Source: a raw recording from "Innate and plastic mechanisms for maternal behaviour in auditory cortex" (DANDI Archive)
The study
The authors image calcium in excitatory or inhibitory neurons of the auditory cortex of female mice while playing pure tones, recorded pup distress calls, and calls morphed to be faster or slower. Virgin females are followed before and during co-housing with a mother and litter, to ask how much of the cortex's sensitivity to pup calls is innate and how experience and oxytocin shape it.

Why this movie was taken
It is one of many recordings and was not chosen for what it shows. Mouse NV25 (listed as C57BL/6), a pup-naive virgin female, is at baseline, before co-housing. In vivo two-photon imaging of a calcium indicator (name not recorded) in inhibitory neurons; a cell brightens as calcium rises with firing. One grey panel. Pure tones in half-octave steps were played; sound times are not stored. The clip is an excerpt (raw frames 881-1114 of 1450), 232 frames about 0.26 s apart, 0 to 59.14 s. A 3-frame (0.8 s) running mean and slight spatial smoothing blur brief events. Contrast is fixed; motion and bleaching are not corrected. Scale is not recorded; the picture may be rotated or mirrored.

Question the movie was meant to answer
Do inhibitory neurons in a pup-naive female change their calcium signal while tones are played, and if so, which cells and when?

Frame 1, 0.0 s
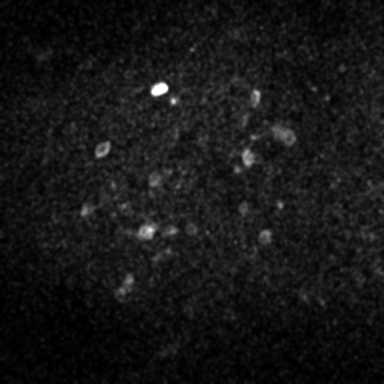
We are looking into the auditory cortex of a pup-naive virgin female, where a sparse population of inhibitory neurons carries a calcium indicator; the unlabelled excitatory cells, which outnumber them, fill the dark space between. In auditory cortex generally, tones reach these interneurons through thalamic and local excitatory input. When they fire, voltage-gated channels admit calcium, and their GABA release then shapes the tuning, gain and timing of their neighbours. Interneuron classes differ in recruitment, and the class of each cell here is unknown. The recording asks which cells change calcium while tones play, a baseline for sensitivity before pup experience.

At this moment roughly a dozen or more cell bodies stand above a dim background that probably includes neuropil. Several, such as the spindle-shaped cell off to one side, have a bright rim and darker centre, as expected when the indicator stays in the cytoplasm and out of the nucleus. One compact soma is saturated throughout: it may be firing strongly, but heavy expression or an unhealthy, indicator-filled cell is equally possible, and clipping would hide further rises. The small spot beside it may be a process or the edge of another cell. One frame cannot separate activity from resting fluorescence, so the dimmer somata are the ones to watch for transients.

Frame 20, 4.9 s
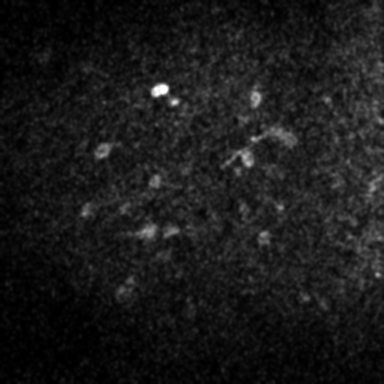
One of the low pair probably clears calcium left from earlier firing as the clip begins. This larger member brightens by 0.8 s, then dims by about a third by 2 s and keeps its place; a faint neuropil glow in its half of the field fades over the same second. Small sideways shifts make refocusing a rival. The other interneurons show no clear transient for about four seconds.

From about 4.4 s neuropil brightens, most strongly at the edge of the field beyond the oval cell above the paired somata, with streak-like processes emerging from it. At the same time a thin process lights up from the paired somata past the neighbouring rim-bright cell, while those somata brighten less.

A volley of synaptic input, perhaps tone-driven, could do this: calcium entering thin dendrites or axons rises quickly because their volume is small, and it need not reach the soma if few spikes follow. A small shift in depth is a serious alternative, since the spindle-shaped cell also gains a short process. How long these signals last, and whether the somata follow, will help separate the two. Without sound times, neither can be tied to a tone.

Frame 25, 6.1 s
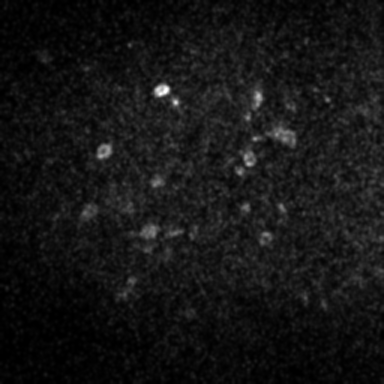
The neuropil is probably clearing calcium after a brief shared input, while the tissue slides slightly through the imaging plane. Over about a second the neuropil loses most of its rise and the thin process fades to a short stub at the paired somata. Their joint rise and fall fits calcium in neurites. Movement is real too: the tissue slides sideways by a little over a pixel, a small fraction of a soma's width, and the spindle-shaped cell loses its process, the rim-bright cell becomes a cleaner ring, and small bodies appear beside it and below the oval cell. Calcium decay would dim a neurite but would not by itself redraw somata, so the process could reflect either, or both if an input such as a sound also made the animal twitch.

The brightest soma now reveals a darker centre, so its nucleus seems to exclude indicator, which weakens the unhealthy, filled-cell explanation. No soma shows a convincing transient: the modest brightening of some cells comes with their change in outline.

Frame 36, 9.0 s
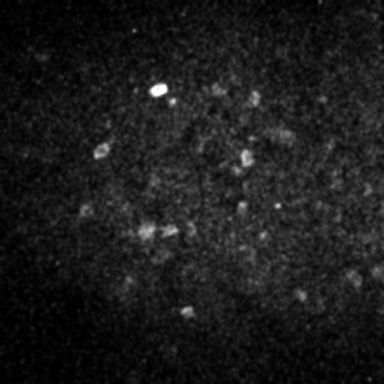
The tissue probably moves to a new depth, so different interneurons enter and leave the imaging plane, and a calcium rise is superimposed at the end. The cells shift sideways together by about three pixels, near a fifth of a soma's width, mostly between 6.1 and 7.2 s. From 6.1 to about 7.9 s the paired somata fade into a diffuse patch, the ring-shaped cell below them shrinks toward a small spot, and a faint central cell is lost, while other bodies emerge toward the lower edge and one side. These opposite changes with a common shift fit displacement better than firing.

From about 8.4 s the neuropil brightens, most around the centre of the cell group rather than at the far edge as at 4.9 s. The brightest soma climbs back to saturation within a second, and the rim-bright cell, the neighbouring pair low in the field and a previously faint cell near the lower edge brighten too. A shared input, from sound or arousal, could raise calcium this way, but the rim-bright cell also changes outline, so depth change remains a rival. The lower-edge cell is a candidate responder; a decay without a change of outline would support activity.

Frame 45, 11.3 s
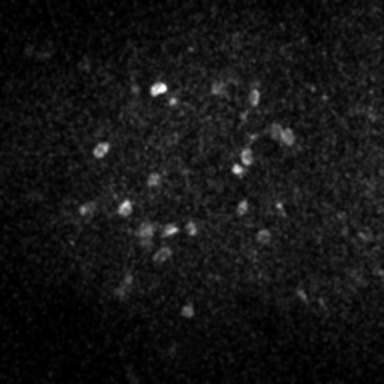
Two interneurons probably fire bursts, giving the most convincing somatic calcium transients so far. The cell to one side of the low pair, barely visible at 9.0 s, brightens sharply between 9.2 and 9.7 s and fades slowly, still bright at 11.3 s. The faint cell near the lower edge, already rising at 9.0 s, peaks near 9.5 s around a dark nucleus and then dims in place. Each loses half its rise in about 1.4 s. Spike-driven calcium entry is fast, while clearance and indicator unbinding are slower, which fits these shapes. Matching decay in two separate cells, while many neighbours do not jump with them, makes a depth change alone a poor explanation. They do not start together: the lower-edge cell rises with the neuropil, which peaks at 9.0 s, and the cell beside the low pair follows as the neuropil fades, so it is delayed or separately driven.

The small cell touching the rim-bright cell brightens later, mostly by 10.2 s, and peaks near 11 s; it may be active, but refocusing is possible. Tissue return probably explains the paired somata, a ring-shaped cell below the low pair and a central cell becoming clearer together, so the earlier view partly returns.

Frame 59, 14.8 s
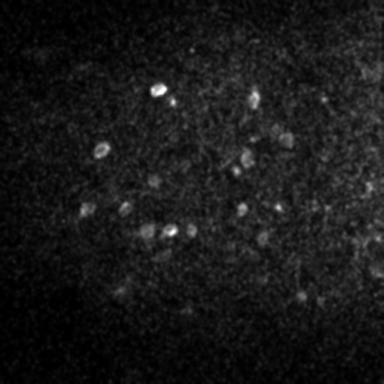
Two interneurons are probably clearing calcium after their bursts. The cell beside the low pair dims mostly by 12.5 s and by 14.8 s is a faint ring around a dark nucleus at the same place. The cell near the lower edge fades smoothly back to its faint starting level by about 13.3 s. Decay in place strengthens the spiking interpretation for both, although some refocusing remains possible. The small cell touching the rim-bright cell dims less steadily, flickering and shrinking, so its activity stays unproven. The small cell at the level of the low pair but nearer the paired somata stays raised from about 11 to 14.5 s without a sharp onset.

The tissue also shifts: the cells slide together by nearly two pixels and back between about 12.5 and 14.6 s, as the ring-shaped cell below the low pair and the paired somata lose definition.

Between 14.3 and 14.8 s, neuropil brightens, mostly on the oval cell's side, with streak-like processes there. The oval cell, one of the low pair and a small spot-like body beyond the low pair brighten too, while the paired somata gain little. This resembles the episodes at 4.9 and 9.0 s, so shared input from sound or arousal is plausible, but repeated brain movement could also do it. Whether these cells decay in place is the next test.

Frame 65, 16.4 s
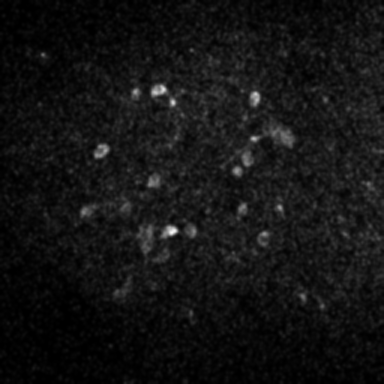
A brief shared input raises calcium in neuropil and at least one interneuron or neurite, and both are now clearing. Neuropil peaks at 15.1 to 15.4 s and fades by about 16.1 s. The spot-like body more than doubles between 14.6 and 15.4 s, then loses half of that rise in about half a second, all in place and without its neighbour rising with it. A small isolated spot beyond the oval cell rises and falls on the same course. Such fast, matched transients in two separate small structures fit calcium; their small size still leaves refocusing possible.

As at 4.9 s, a thin process appears alongside the rim-bright cell with the neuropil, while the paired somata merge into a diffuse patch tapering to a bright spot. The process fades with the neuropil, as neurite calcium would, but the link at the paired somata outlasts it and a cell below the spot-like body sharpens into a ring, so some depth change probably accompanies the response. A body beside the brightest soma also brightens smoothly to a peak near 16.2 s; it could be firing late or coming into focus.

The oval cell stays bright, then dims, but it changes from elongated to rounded, so its response is unproven.

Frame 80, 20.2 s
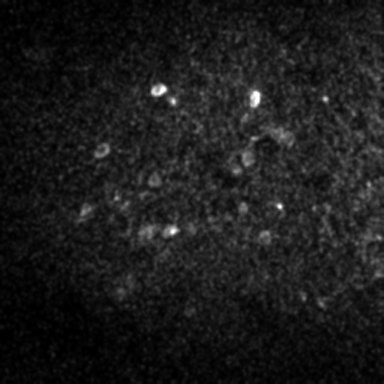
Shared input probably raises calcium in neuropil and a few interneurons at the end of this interval, after about three seconds of mostly slow drift. Between 19.7 and 20.2 s, neuropil brightens broadly. The oval cell above the paired somata, the spot-like body and the small isolated spot beyond the oval cell brighten with it. The paired somata, the rim-bright cell and the spindle-shaped cell gain much less, and outlines hold, so this favours activity. The same three structures took part in the last episode, although the oval cell also brightened briefly near 18.4 s without the neuropil.

The timing is suggestive. The rises at 4.9 and 15.1 s and the present one fit a single spacing of about 5.1 s, with one turn near 10 s lacking a new neuropil rise; the 9.0 s rise falls outside it. A sound played at a fixed interval, with only some tones effective here, would produce such a pattern. Sound times are missing, and arousal or movement could also recur.

Before this, the body beside the brightest soma and the earlier bursting cell faded, while one of the low pair changed outline, so slow depth drift probably continues.

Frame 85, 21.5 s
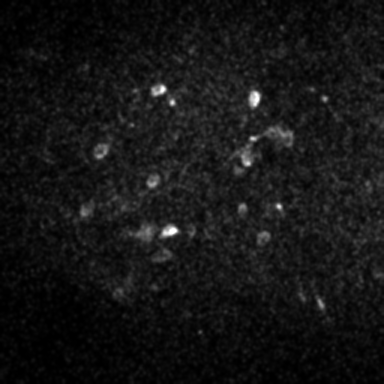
The neuropil is probably clearing calcium after a brief shared input. Neuropil and its streak-like processes peak around 20.5 to 20.7 s and are nearly gone by 21.5 s. The spot-like body and the isolated spot beyond the oval cell also dim in place, which fits decay. The oval cell stays near saturation to about 21.2 s and has only begun to dim.

The thin process beside the rim-bright cell appears from 20.5 s and fades by 21.5 s, and fine neurites near the central cell come and go with it. The cells hardly shift sideways during the episode, so calcium in these neurites explains their rise and fall at least as well as movement does. Some depth change is still possible: the central cell sharpens into a ring and the body below the low pair re-emerges, though the fading background glow would also unmask them. Movement and neuropil activity may share a cause. In other mice, pure tones can trigger brief whisker and body twitches (PMC13326863).

One of the low pair brightens by 21.0 s and stays bright as the neuropil fades; it may be firing, but it also broadens, so refocusing remains possible.

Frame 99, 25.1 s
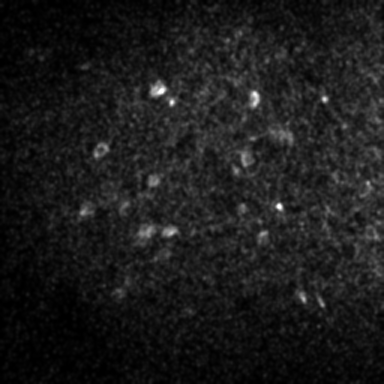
One interneuron, the small cell next to the spot-like body, probably fires a short burst while the neuropil is quiet. It brightens in place by 22.0 s, peaks near 22.8 s, and is back near its starting level by 23.8 s, keeping roughly its size. The spot-like body dims meanwhile and most neighbours stay flat, so spike-driven calcium fits better than displacement, though local refocusing cannot be excluded. The burst comes about two seconds after the neuropil peak, so this cell does not simply follow the shared input.

The oval cell drops out of saturation by 22.0 s, revealing a dark nucleus, and the brighter of the low pair dims gradually; both fit calcium clearance, perhaps with some refocusing.

By 25.1 s neuropil brightens broadly again, about five seconds after the last rise. The spot-like body and the isolated spot join it, already rising by 24.6 s, while the paired somata do not. Their repeated participation strengthens the case for recurring shared input, but neither tone nor movement is excluded.

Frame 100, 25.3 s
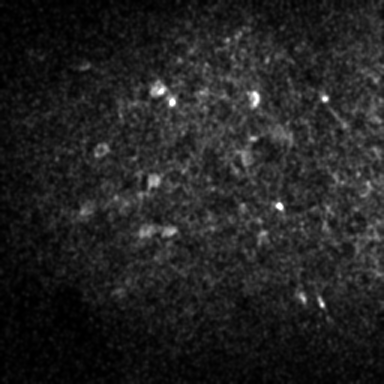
The shared calcium rise is still building in neuropil and spreading to more structures. In this single 0.26 s step the neuropil brightens further, and the small spot beside the brightest soma rises into saturation in place while that larger soma changes little. That selectivity fits calcium, as at 20.2 s, though so small a body is easily refocused. The spot-like body beyond the low pair keeps rising too, and the central cell brightens by about 40%. The central cell also squares off, so it is a candidate rather than a clean responder.

Several cells lose contrast: the paired somata blur further, the rim-bright cell loses its outline as the stub of process above it brightens, and a ring-like cell near the low pair nearly vanishes. Their own signal does not drop; the surrounding neuropil brightens around and over them, so masking explains much of this. Depth change remains possible but is not needed.

A thin process now joins the isolated spot to a second point, suggesting that the spot is part of a neurite or a small cell's tip. Calcium or refocusing could reveal it. This rise again begins about 5.1 s after the last, as a regularly repeated sound would produce.

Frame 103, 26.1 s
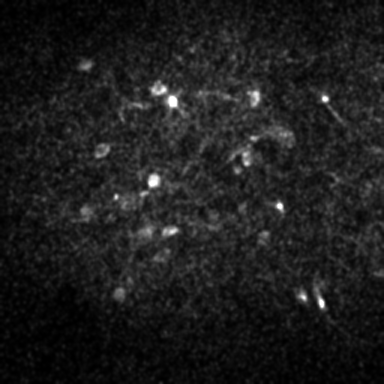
The neuropil is clearing calcium after the largest shared rise so far, while several interneurons peak. The neuropil peaks at 25.6 s and has lost about half its rise by 26.1 s. Neurites sharpen beside the brightest soma's spot and toward the oval cell, an arched process again links the paired somata, and streak-like processes brighten toward the lower edge. So many neurites appearing at once, just after the neuropil peak and with almost no sideways shift, fits calcium in their shafts. The rim-bright cell resolves into separate parts and bodies emerge near the lower edge and below the low pair, so some depth change, or loss of the masking glow, probably contributes.

The central cell is a strong candidate for firing: it more than doubles between 24.8 and 25.9 s and approaches saturation as the neuropil fades, although it rounds up and lacks a dark nucleus, so refocusing remains possible. The spot beside the brightest soma is also saturated and looks larger, while the brightest soma itself barely gains. The spot-like body and the isolated spot, which led the rise, have just begun to dim. One of the low pair brightens while its partner blurs.

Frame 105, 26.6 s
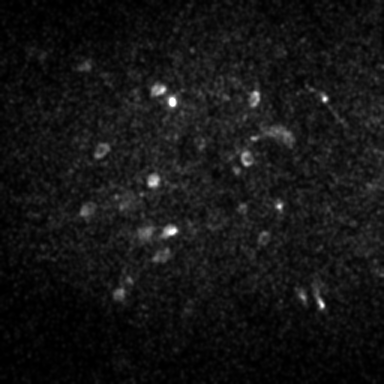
The neuropil is finishing its calcium clearance, and the cells that rose with it are decaying. Background dims further, and the neurites near the brightest soma and toward the oval cell are faint by 26.4 s and gone by 26.6 s. With the glow gone, the rim-bright cell stands out again as a ring around a dark nucleus, and the oval cell and a small cell below also show clearer rims. Unmasking explains part of this; a small return in depth may explain the rest.

The central cell falls from near saturation at almost constant position and size, the in-place decay expected after spiking, so firing gains support; the short process beside it fades too, leaving some refocusing possible. The spot-like body and the isolated spot also lose a good part of their rise in place. The spot beside the brightest soma shrinks but remains saturated, hiding any decay of its calcium.

The brighter of the low pair instead gains brightness as the neuropil falls, as it did after the 20.2 s rise. This may be delayed firing, but it broadens again, so displacement remains a rival. The isolated spot now shows process on both sides, which makes a bead or small swelling on a neurite more likely than a cell's tip.

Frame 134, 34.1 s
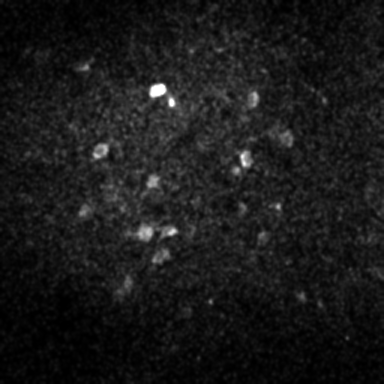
The brightest soma rises slowly, but so do several others, so this may be slow drift in depth rather than its own firing. It brightens in place from about 29.2 s, saturates around a dark nucleus by 31.5 s and fills in by 34.1 s. Over the same seconds the rim-bright cell, the dimmer of the low pair and the body below that pair also brighten, while the brighter of the pair and the oval cell dim. Such opposite slow changes across the field fit displacement well; sustained firing, alone or under a shared slow drive, remains possible. The climb starts with quiet neuropil.

The central cell dims in place by 29.2 s after a small second rise near 28 s, supporting its earlier firing. The spot beside the brightest soma also leaves saturation by then, showing the decay that was hidden before.

From 33.5 to 34.1 s neuropil brightens on the side of the low pair and the spindle-shaped cell, while the far side beyond the oval cell stays quiet. The spot beside the brightest soma and the central cell join it. This rise falls off the 5.1 s spacing of earlier ones, and the turn near 30.5 s brings no neuropil rise. A tone that does not drive this patch would leave such a gap; the off-beat rise suggests an additional, perhaps spontaneous, source.

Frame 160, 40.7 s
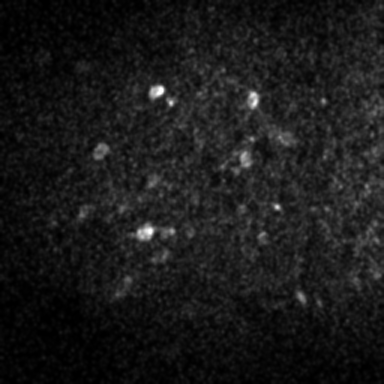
A second shared calcium rise follows within two seconds, in a different part of the tissue. After the 34.1 s rise fades, neuropil brightens again from about 35.1 to 35.8 s, now on the oval cell's side and the field edge, and is quiet by 36.4 s. A thin process again appears beside the rim-bright cell with it. This rise comes 10.0 s after the 25.6 s peak, two turns of the 5.1 s spacing. By 40.7 s, one turn later, neuropil brightens once more, strongest on the oval cell's side. Auditory cortex is tonotopic at large scale, with mixed tuning locally (PMC5614559), so different tones could recruit different patches, but uneven tissue tilt is possible.

The brightest soma, still filled in at 35.1 s, shows a dark nucleus inside a bright rim by 36.4 s, then slowly dims in place without reaching baseline by 40.7 s. Calcium clearance or slow drift could do this. The spot beside it dims sooner, by 35.1 s.

At 40.7 s the oval cell brightens sharply around its dark nucleus with little change in outline, a good candidate for firing. The spot-like body gains modestly, and the low-pair member that was the dimmer one before about 32 s, now the brighter, also rises. The rim-bright and spindle-shaped cells blur, so displacement may contribute.

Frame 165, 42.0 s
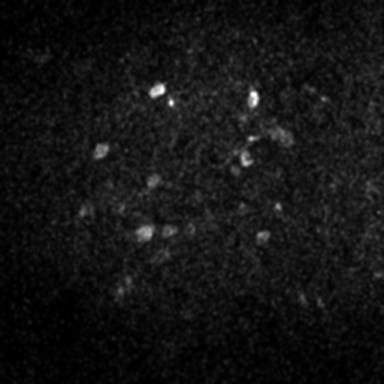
The neuropil is probably clearing calcium after the shared input. The neuropil stays bright to about 41.0 s, fades between 41.2 and 41.5 s and is low by 42.0 s, a course of about a second like those of earlier episodes. The spot-like body eases with it, and the brighter of the low pair leaves saturation and dims step by step at the same position. Both fit calcium clearance after activity, but the pair's other member changes from a small spot into a rounded body, so refocusing contributes.

The thin process beside the rim-bright cell is strongest with the neuropil and weakens as it fades, as calcium in a neurite would. Displacement shows elsewhere: the paired somata join a bright spot by an arched link at 41.5 s, and the rim-bright cell opens from a ring into a C shape. The oval cell dims slightly by 41.5 s, then narrows and fills in by 42.0 s. That second brightening comes after the neuropil's fall and with a new outline, so it is a less clean response than the first.

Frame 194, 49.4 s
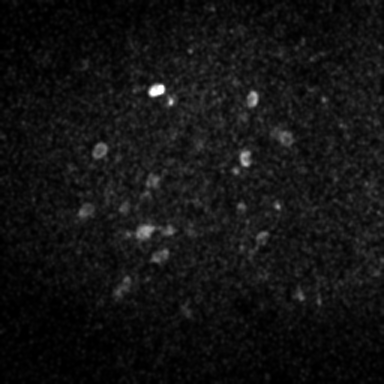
The brightest soma rises slowly again, and again other cells rise with it. Its earlier rise has eased enough by 42 to 45.6 s to show a darker centre, then the soma brightens between 45.6 and 46.9 s and stays saturated to 49.4 s. It keeps its place and size and the spot beside it barely changes, as firing would allow. But the rim-bright cell and the body below the low pair also brighten over these seconds, as they did from 29.2 s, so slow drift in depth explains the change equally well. No broad neuropil rise is evident beforehand, including at the turn near 46 s expected from the 5.1 s spacing.

The oval cell dims by 43.3 s and is faint by 46.9 s, consistent with calcium clearance; the return of its rim and darker centre suggests some refocusing too. It partly recovers by 49.4 s. A small cell on the side of the low pair toward the paired somata brightens around 44.5 s and fades by 45.6 s, but the pair brighten or broaden too, so firing is uncertain.

Other outlines support slow drift: the arched process disappears by 44.5 s, the spindle-shaped cell closes into a ring, and the body below the low pair re-emerges.

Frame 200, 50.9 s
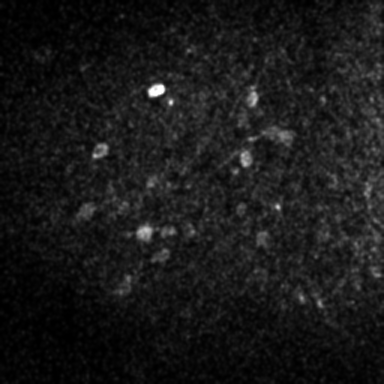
A shared calcium rise begins again in the neuropil, on the side beyond the oval cell. It starts at about 50.4 to 50.7 s and is strongest at the field edge by 50.9 s. That is 10 s after the 41.0 s peak, again two turns of the 5.1 s spacing seen before, which favours a regularly repeated sound over irregular arousal. A tone could act by direct auditory input or by making the animal twitch.

The rim-bright cell closes from a C toward a ring at about 50.4 s and the paired somata begin to smear, so outline changes start with the neuropil rise rather than clearly before it. The cells barely shift sideways. By 50.9 s the thin process runs past the rim-bright cell and streak-like neurites sharpen toward the lower edge; calcium in neurites or a small depth change could do this.

The spot-like body brightens with the rise, as it did in earlier episodes, though less. No soma gives a clean response: the oval cell narrows and dims slightly, the brighter of the low pair rounds up, and a body beside its partner emerges. The brightest soma stays saturated, while its small spot and the isolated spot do not join.

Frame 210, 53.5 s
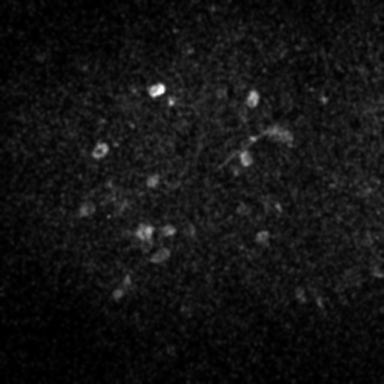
Neuropil calcium probably rises twice in quick succession, the second time weakly. The first rise, which peaked near 51.0 s, falls by 51.5 to 51.7 s, and the arched process breaks up with it. At about 52.2 s neuropil brightens slightly again, then fades by 53.0 s. The process returns with this second rise but remains clear at 53.5 s beside quiet neuropil, while the spindle-shaped cell opens into a clean ring and bodies near the lower edge sharpen. Displacement, or calcium lasting longer in this one neurite, therefore outlasts the neuropil signal, so depth change alone need not produce the glow. The second rise comes too soon for another turn of the 5.1 s spacing, so a later arousal or movement response is a plausible source.

The oval cell is the best candidate for firing: it brightens with the second rise, then eases in place, though it narrows somewhat. The spot-like body stays raised until about 52.5 s and falls by 53.3 s. The brightest soma loses part of its saturation and shows a darker interior from about 52.2 s, through clearance or drift. The brighter of the low pair dims but becomes lobed, so decay and refocusing cannot be separated.

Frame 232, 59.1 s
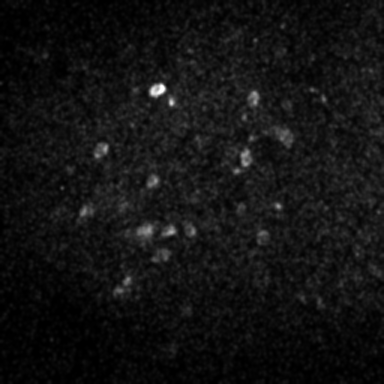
A local group of interneurons around the low pair may share a brief calcium rise near 58 s. The small cell on the side of the pair toward the paired somata brightens most: a faint ring at 57.3 s, it roughly doubles by 58.1 s and has lost most of that rise by 59.1 s. It is the cell that brightened near 44.5 s. The cell that burst near 9.5 s, on the opposite side of the pair, stays faint. The dimmer member of the pair, the body below it and, farther away, the rim-bright cell and the small cell touching it rise too. A modest neuropil rise, strongest around this group, accompanies them from about 57.3 to 57.9 s, which supports shared input, but several outlines change, so refocusing remains a rival. This rise falls off the 5.1 s spacing, and the turn near 56 s passes quietly.

The oval cell dims gradually and regains a darker interior, as expected if it is clearing calcium. The brightest soma dims, brightens again with the 57.6 s rise and still has a saturated rim at the end.

Slow tissue displacement probably continues: the arched process breaks up by 55.3 s, and the rim-bright cell becomes a clean ring, then narrows.

The clip therefore supports changing interneuron calcium in several cells, and the repeated spacing of neuropil rises hints at the tone schedule, but no cell can be assigned to a particular tone.

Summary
Sparse inhibitory neurons of auditory cortex take up calcium when they spike; in general, thalamic and local excitation drives them and their GABA release shapes neighbouring cells. Here neuropil brightens repeatedly, usually for about a second. Seven rises, peaking near 4.9, 15.1, 20.5, 25.6, 35.6, 41.0 and 50.9 s, fit one spacing of about 5.1 s with some turns skipped. Others, at 9.0, 34.1, 52.3 (weak) and 57.6 s, do not. Rises differ in place: those at 4.9, 35.6 and 50.9 s favour the edge beyond the oval cell, that at 34.1 s the opposite side, and those at 20.5 and 25.6 s most of the field.

Thin processes light up with most rises. The tissue shifts sideways by about three pixels between 6.1 and 7.2 s, but hardly at all during the 20.5, 25.6, 35.6 and 50.9 s rises, so neurite calcium explains much of the redrawing at least as well as displacement. Depth changes cannot be measured here.

A few somata probably fire individually. The cell beside the low pair (from 9.2 s) and the cell near the lower edge (from 8.4 s) each lose half their rise in about 1.4 s, in place. The central cell (25.3 s) and the small cell near the spot-like body (22.8 s) also rise and decay in place. The brightest soma rises slowly from 29.2 s and again from 45.6 s, but the rim-bright cell and the body below the low pair rise with it, so slow drift is a serious rival.

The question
Partly yes. Inhibitory neurons probably change calcium, and the spacing makes a link to tones likely. Sound times are not stored, but three other pure-tone recordings from this dataset, one from this mouse and two from others, show rises at the same 5.1 s spacing, at nearly the same point in the frame count; a pup-call recording from this mouse does not. Tones played on a fixed frame schedule would explain this. The most repeatable followers are the spot-like body (15.4, 20.6 and 25.7 s, weaker at 41 and 51 s), the isolated spot (15.4, 20.7 and 25.7 s) and the oval cell (about 15, 20.5 and 41 s). The central cell and the spot beside the brightest soma join strongly at 25.6 s only. The two bursting cells near 9.5 s start with or just after an off-schedule rise, so they are not clearly tone-driven. Which frequency was played when remains unknown.

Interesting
1. Neuropil rises follow a 5.1 s schedule but skip turns near 10, 30.5, 46 and 56 s and change place. Different tones may recruit different patches, and ineffective ones none. Confidence is high for the spacing, moderate for tones as the cause and low for frequency maps. Aligning the recording to the tone list would test it.

2. A sound could act by direct auditory input or through movement: in other mice, pure tones can trigger whisker and body twitches (PMC13326863). Thin processes appear with most scheduled rises but hardly with the 34.1 s one, and at 53.5 s one outlasts the glow. Confidence in either cause is low. A calcium-independent reference fluorophore with pupil and whisker video would separate them.

3. The isolated spot lies along a thin process at 25.3 s and joins three successive scheduled rises, but not those at 34.1 or 50.9 s. It may be a neurite swelling with selective calcium entry. Confidence is low, since refocusing could reveal it. Fast volumetric imaging across tones, with the parent cell traced, would test this.

